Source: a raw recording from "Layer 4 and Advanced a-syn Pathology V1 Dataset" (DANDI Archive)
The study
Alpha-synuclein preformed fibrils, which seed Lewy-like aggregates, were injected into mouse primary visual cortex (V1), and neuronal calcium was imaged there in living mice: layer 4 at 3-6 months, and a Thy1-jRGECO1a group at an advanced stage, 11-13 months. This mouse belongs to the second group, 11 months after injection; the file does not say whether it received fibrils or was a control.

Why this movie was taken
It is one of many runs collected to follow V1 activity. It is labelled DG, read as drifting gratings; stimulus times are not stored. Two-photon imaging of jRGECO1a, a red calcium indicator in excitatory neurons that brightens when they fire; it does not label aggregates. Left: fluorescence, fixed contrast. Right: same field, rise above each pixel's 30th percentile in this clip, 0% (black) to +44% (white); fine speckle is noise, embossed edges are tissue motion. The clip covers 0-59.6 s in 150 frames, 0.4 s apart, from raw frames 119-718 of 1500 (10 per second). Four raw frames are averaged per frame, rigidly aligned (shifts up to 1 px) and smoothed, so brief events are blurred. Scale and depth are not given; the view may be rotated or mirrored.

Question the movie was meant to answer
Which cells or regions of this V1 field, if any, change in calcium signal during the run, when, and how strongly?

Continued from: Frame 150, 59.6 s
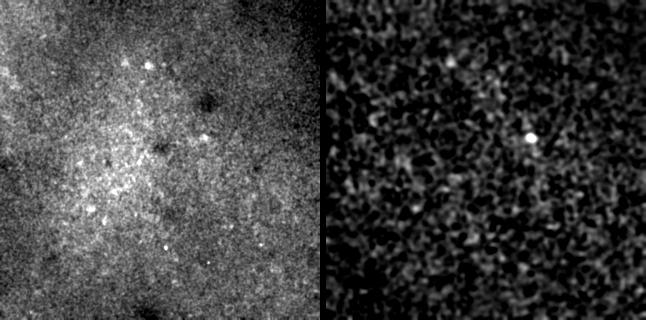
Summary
Excitatory V1 neurons report their spiking through jRGECO1a: spikes admit calcium, the sensor brightens, and pumps and buffers return it toward rest. Two kinds of activity overlap here. The neuropil of the whole field rises by about 2-8% roughly every 4 s, with crests at 4.0, 7.4, 11.8, 16.4, 19.6, 25.2, 28.0, 31.6, 35.4, 39.6, 43.6, 47.6, 51.6 and 54.4 s, and another beginning at 59.6 s. Single cells fire sparsely on top, more often near crests than troughs, though some fire between them. One soma at the edge of the puncta-rich neuropil gives most of the large bursts: at 3.6-4.8, 10.4, 15.2-16.8, 22.8-23.2, 28.0-28.8, 34.8-35.6 and 39.6-40.4 s, with weaker ones near 47.2 and 56.0 s. A far-side neuron repeats at 4.0, 7.6, 11.6, 34.8 and 47.2 s. Most other bursts last about a second or less; sustained ones probably reflect repeated spiking. The larger upper body rises and falls on its own schedule. The gaps and most static puncta do not follow the field's brightness, so movement explains little of these changes.

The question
The movie answers this in part. Individual compact bodies change strongly, many beyond the +44% display limit, so their true peaks cannot be read. The best cases are the recurring soma, the body at 25.2-26.0 s, the body beside the vessel-like gap at 43.6-44.0 s, and the last-firing body at 59.6 s. The whole field also responds weakly and rhythmically. Gratings are known to drive V1 neuropil reliably (PMC5519560), and two other grating runs of this dataset, one from this mouse, show the same 4.0 s spacing with steady timing; one spontaneous run shows only a far weaker, drifting wobble. A stimulus cycle is therefore the likely cause, but stimulus times are missing, and movement or arousal locked to the stimulus is not fully excluded. Orientation preference and fibril effects cannot be assessed.

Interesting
1. The neuropil rhythm is shared across the field, while single cells join only some crests. Input may reach many processes but bring few neurons to threshold. Confidence in the rhythm is high, in its cause moderate. Stimulus, running and pupil records would test it.

2. The upper body keeps high fluorescence between rises and ignores the rhythm, while a small punctum beside it stays steady. It could be unusually active, have raised resting calcium, or be rich in sensor. Confidence that it fires is fairly high; the cause is uncertain. A calcium-independent marker would help.

3. Two bright puncta beyond the puncta-rich neuropil persist from 0.0 to 59.6 s with no clear rise. jRGECO1a collects in lysosomes, and such spots are brighter at rest and respond less (PMC4846379); lipofuscin is another possibility. Confidence that they are largely static is fairly high; their identity is a guess. Spectral imaging and post-mortem LAMP1 staining, with phospho-synuclein as a separate check for aggregates, could identify them.

